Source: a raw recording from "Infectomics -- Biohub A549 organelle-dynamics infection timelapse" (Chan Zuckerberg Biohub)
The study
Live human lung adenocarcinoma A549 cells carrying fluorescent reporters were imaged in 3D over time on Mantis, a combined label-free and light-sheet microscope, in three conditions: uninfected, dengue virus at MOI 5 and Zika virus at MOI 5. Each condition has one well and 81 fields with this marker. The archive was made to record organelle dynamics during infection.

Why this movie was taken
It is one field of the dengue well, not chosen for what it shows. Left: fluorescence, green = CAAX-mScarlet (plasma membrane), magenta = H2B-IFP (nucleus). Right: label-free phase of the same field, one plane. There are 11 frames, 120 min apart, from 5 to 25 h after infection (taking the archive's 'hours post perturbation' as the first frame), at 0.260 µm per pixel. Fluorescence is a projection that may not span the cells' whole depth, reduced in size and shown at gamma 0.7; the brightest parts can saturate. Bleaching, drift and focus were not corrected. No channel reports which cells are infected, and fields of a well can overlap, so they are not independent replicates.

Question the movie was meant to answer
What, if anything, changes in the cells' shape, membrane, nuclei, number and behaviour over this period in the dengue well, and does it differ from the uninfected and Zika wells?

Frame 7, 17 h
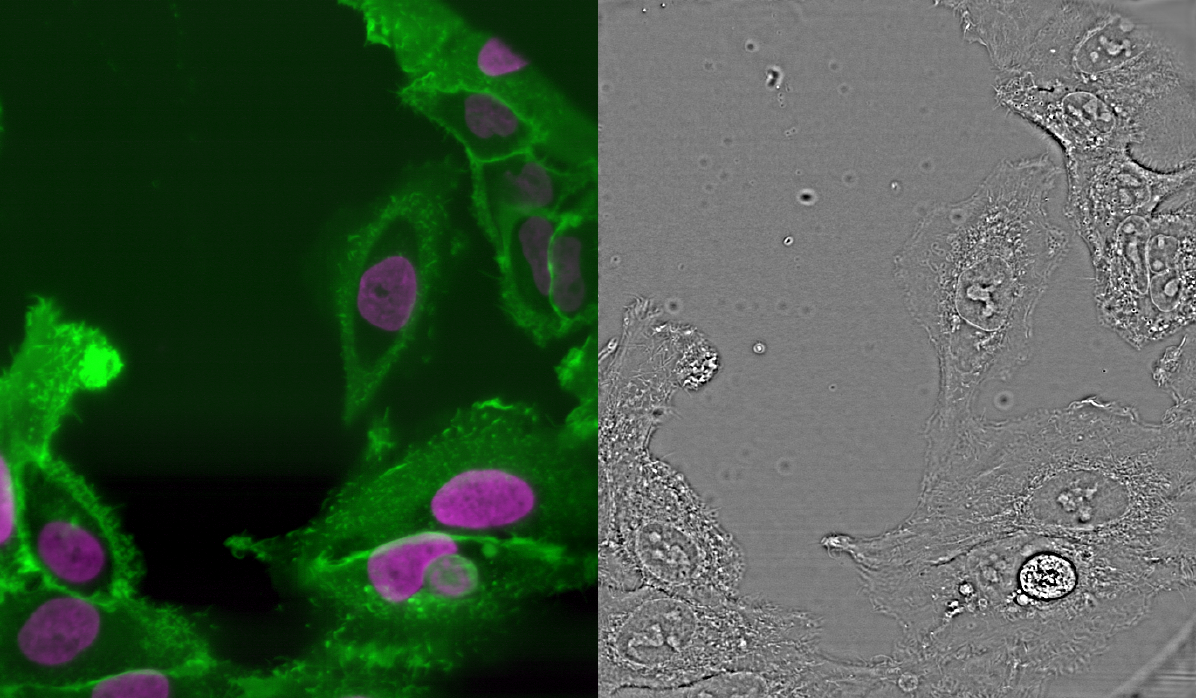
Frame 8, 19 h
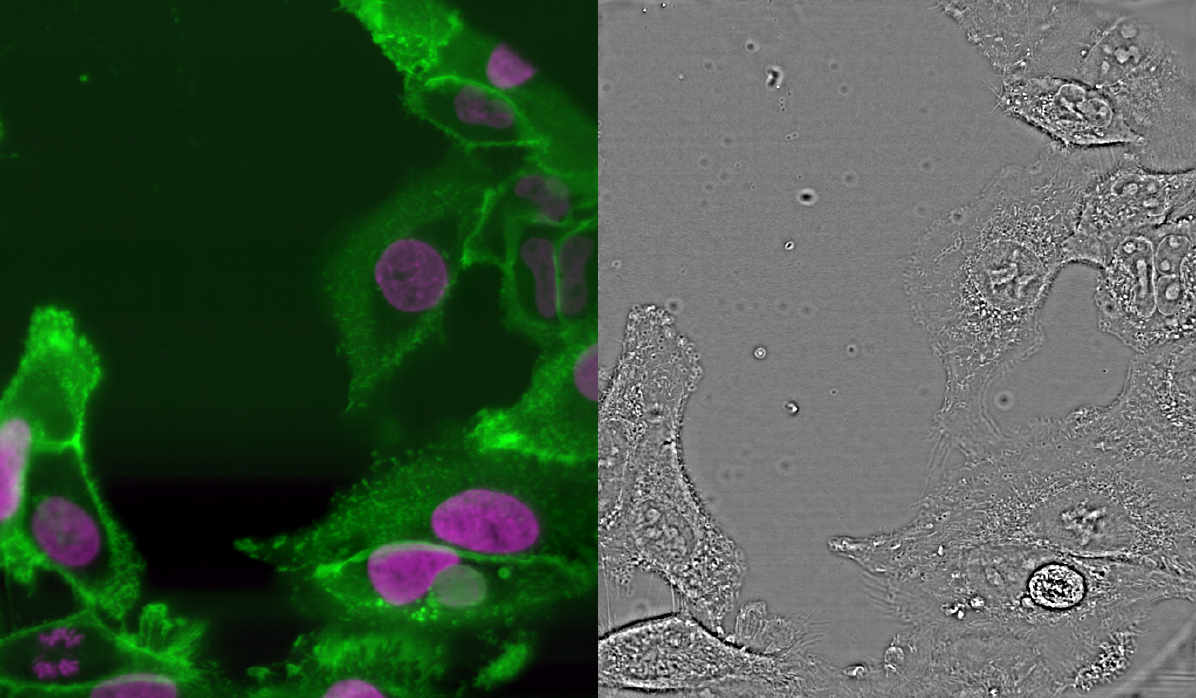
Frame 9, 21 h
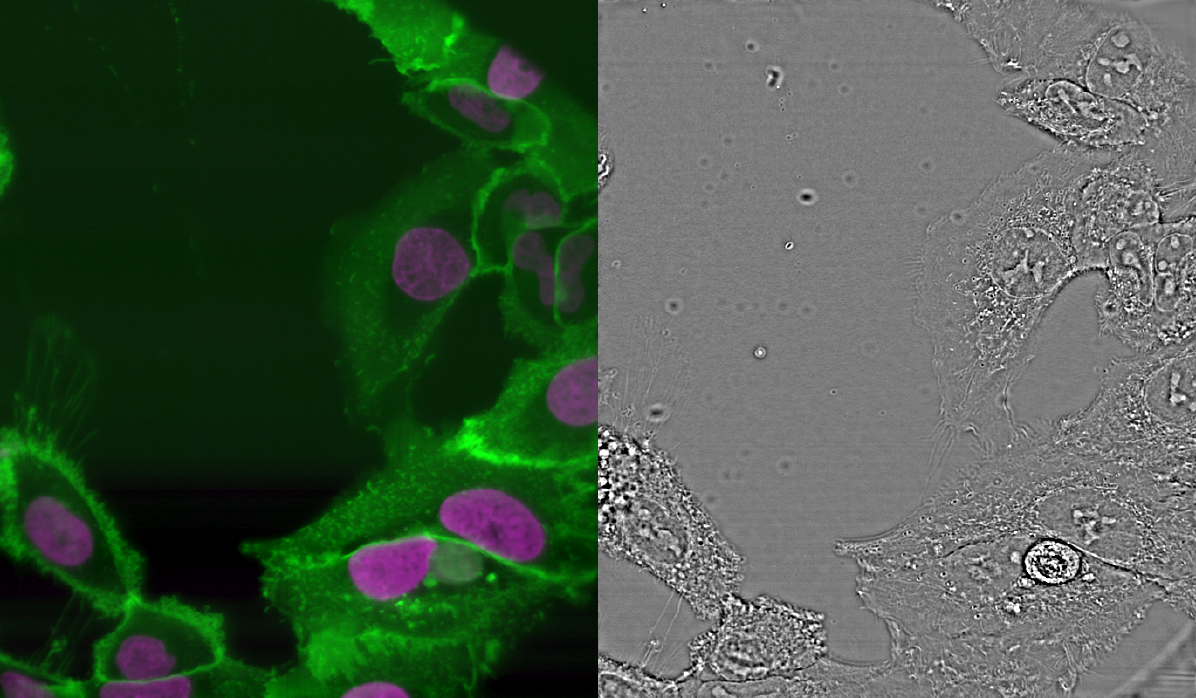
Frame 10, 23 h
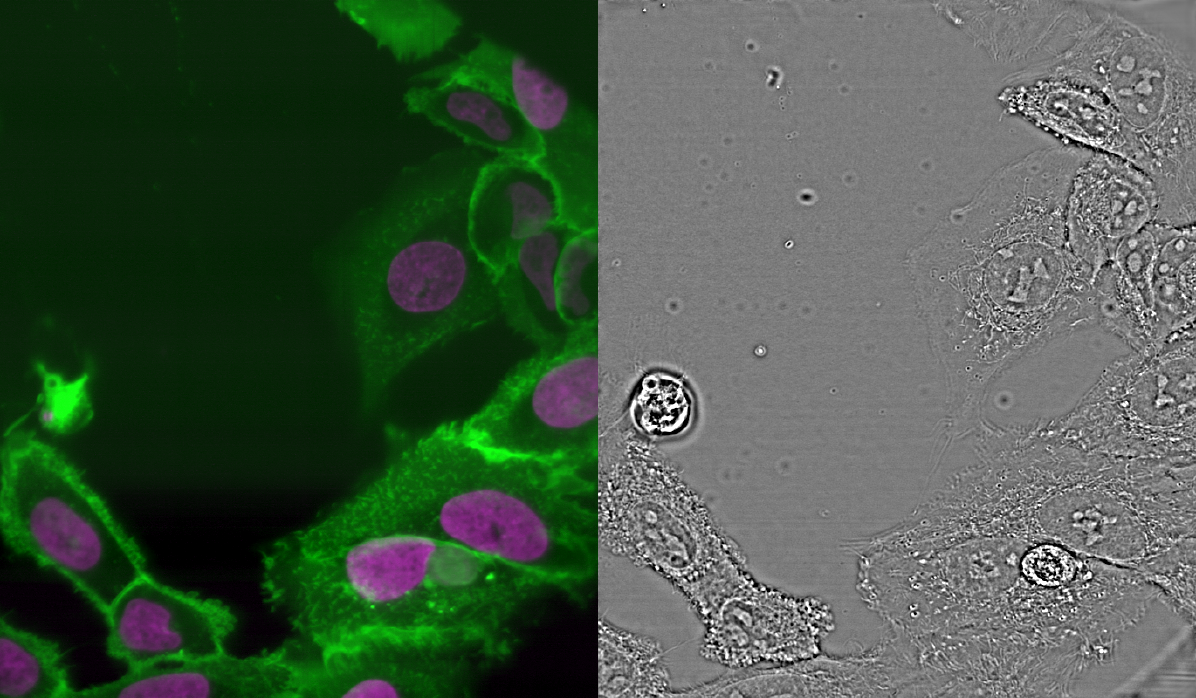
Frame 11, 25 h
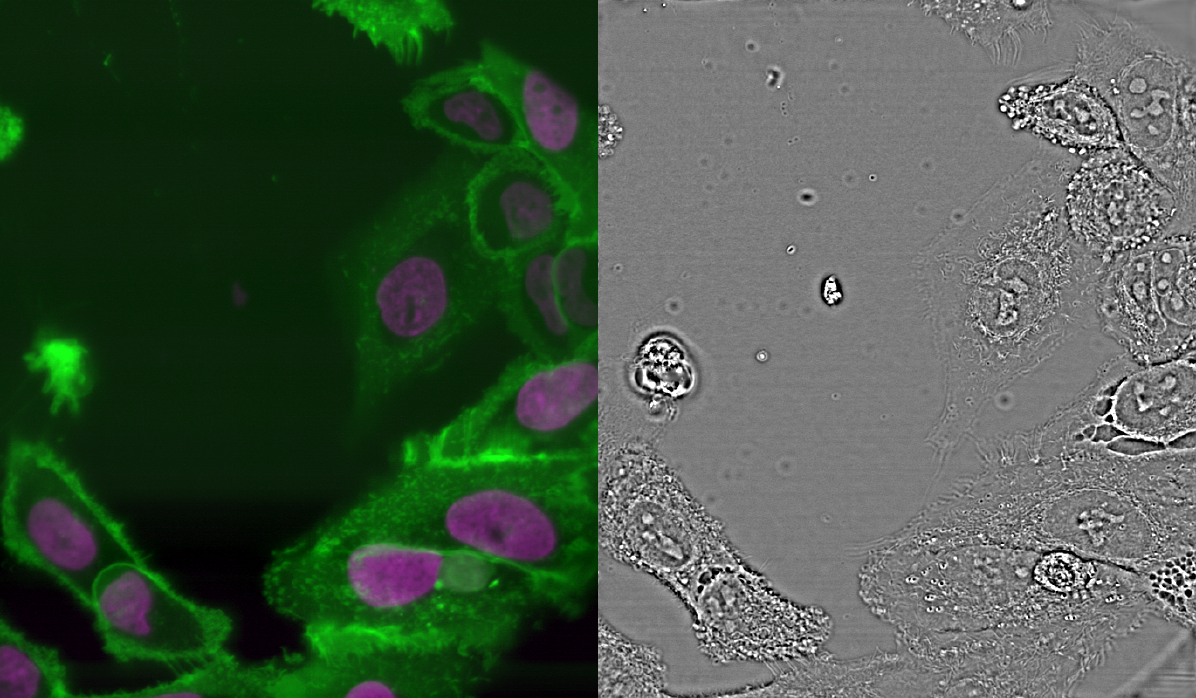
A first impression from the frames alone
Large perinuclear vacuoles appear in two separate cells in the same 2 h interval. Seen: smooth rounded spaces surround one nucleus and a honeycomb occupies a second cell at 25 h. Both are absent at 23 h, and no sharp CAAX line bounds them. Known: Zika can cause ER-derived vacuolation, and flaviviruses remodel the ER. Inference: near-simultaneous onset late in the dengue well suggests a shared cause such as synchronous infection, osmotic or medium stress, or phototoxicity. The two uninfected fields compared showed none, but there is one well per condition and no infection marker.

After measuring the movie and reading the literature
Cells in dengue well suddenly fill with vacuoles
Between 23 and 25 hours after dengue virus was added, three of roughly 30 still-spread lung cells filled the space around the nucleus with watery-looking bubbles, while none of about 58 uninfected cells did; whether the virus caused it is untested.

Untested here: infection of these cells, the membrane the vacuoles come from, and their fate. No viral, ER or endosome marker exists in the record, each condition has one well, and the movie ends at 25 h.

What is seen is clear. At 23 h two spread cells at the right of the field have ordinary granular cytoplasm; at 25 h one has smooth chambers round its nucleus and the other a honeycomb. Overlapping field 006001 shows both cells whole, each nucleus ringed by dark, bright-walled compartments about 1-4 µm across. A separate dengue field, 005000, has a third cell that is normal at 23 h and honeycombed at 25 h; it does not overlap the first. A fourth cell is partial.

In all, 3 of roughly 30-34 dengue-well cells are clearly vacuolated, against 0 of about 58 uninfected. The one Zika field has about 24 cells, mostly without vacuoles, several granular or dying, one equivocal. Fisher p is 0.048 against uninfected, 0.075 if Zika is pooled with the equivocal cell counted. Cells share wells and the test was post hoc, so no condition effect is proved.

A detector for bright-walled holes rose from 6-7 to 13-16 at 25 h on these cells; maxima were 7-8 in uninfected and 10 in Zika, but 005000 also reached 10 earlier. Two simpler detectors failed. The phase panel is one reconstructed plane, so small focal changes matter, but neighbours stay sharp and two acquisitions agree. Fluorescence is a projection, so the missing CAAX outline is weak evidence. Nuclear shrinkage of 15% and 7% is not secure, since controls varied from -4% to +7%.

The inferred explanation is a late virus-associated vacuolation, perhaps swelling of the ER. The nearest paper opened, PMC5342458, already lists dengue vacuoles as presumably ER-derived, and Zika's vacuoles were filmed (as described in PMC6971992). What remains as possibly new is the onset within 2 h, seen live in a dengue-treated A549 well.

The first reader's shared cause is suggestive only: all three cells turned in the last interval, but a rising late hazard would do the same, and most neighbours were spared. Local stress and macropinosome vacuoles, known in A549 (PMC9267113), remain rivals. Blinded counts in all 81 fields per well, with viral and ER staining, would decide.

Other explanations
1. Stress in this well or late in the run (medium, osmotic, light), virus not the trigger: 0.3. For: all three appear in the last interval, and 005000 has blebbing dead cells. Against: most neighbours unaffected; uninfected fields on the same schedule show none.
2. Rare spontaneous vacuolation or death: 0.15. For: 0 of about 58 still allows a rate of roughly 5%. Against: three within one interval.
3. Focus, reconstruction or other artefact: 0.03. Against: local change, sharp neighbours, two acquisitions of the same cells.
4. Lipid droplets: 0.02. Wrong phase sign.
Compartment, on its own scale: ER/nuclear envelope 0.45; macropinosome or endosome 0.3 (A549 can form these, PMC9267113); mitochondrial or undetermined 0.25.

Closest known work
Nearest opened: PMC5342458 (passages), a review saying dengue and West Nile viruses induce vacuoles presumably from ER components, mechanism unknown, with dengue in Vero and hepatoma cells cited. Same virus and kind; other cells. Left as new: a live, label-free record of onset within 2 h in a dengue-treated A549 well, if these cells are infected.
PMC6971992 (passages): describes Zika time-lapse and EM of ER-derived vacuoles then paraptosis-like death; other virus. The primary paper PMC5470047 could not be opened.
PMC10476378 (passages): DENV3 in U251, vacuolized cells and hypertrophic ER by EM at 4 days.
PMC7508361 (passages): Zika in myoblasts, vacuolization by EM.
PMC9555206 (passages): Zika vacuoles in neural progenitors.
PMC8121593 (passages): dengue-exposed blood monocytes vacuolate by 24 h.
PMC11496782 (passages): label-free live JEV in Vero at 24 h; perinuclear structures identified as convoluted membranes, not fluid vacuoles.
PMC9267113 (passages): drug-induced macropinosome vacuoles in A549.

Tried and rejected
Simple dark-hole counts and deep-hole clusters failed to separate conditions. The refined detector was tuned after seeing the cells, so it is not a blind test. Fixed-threshold nuclear area was confounded by fading. Half-maximum area gave controls from -4% to +7%, which corrects the range in my first draft. CAAX lining was not found but cannot be excluded. Small-patch matching suggested an overlap of 005000 with main (0.9); whole-overlap correlation rejected it. Other dengue fields and the third uninfected field were not opened (five-movie limit).

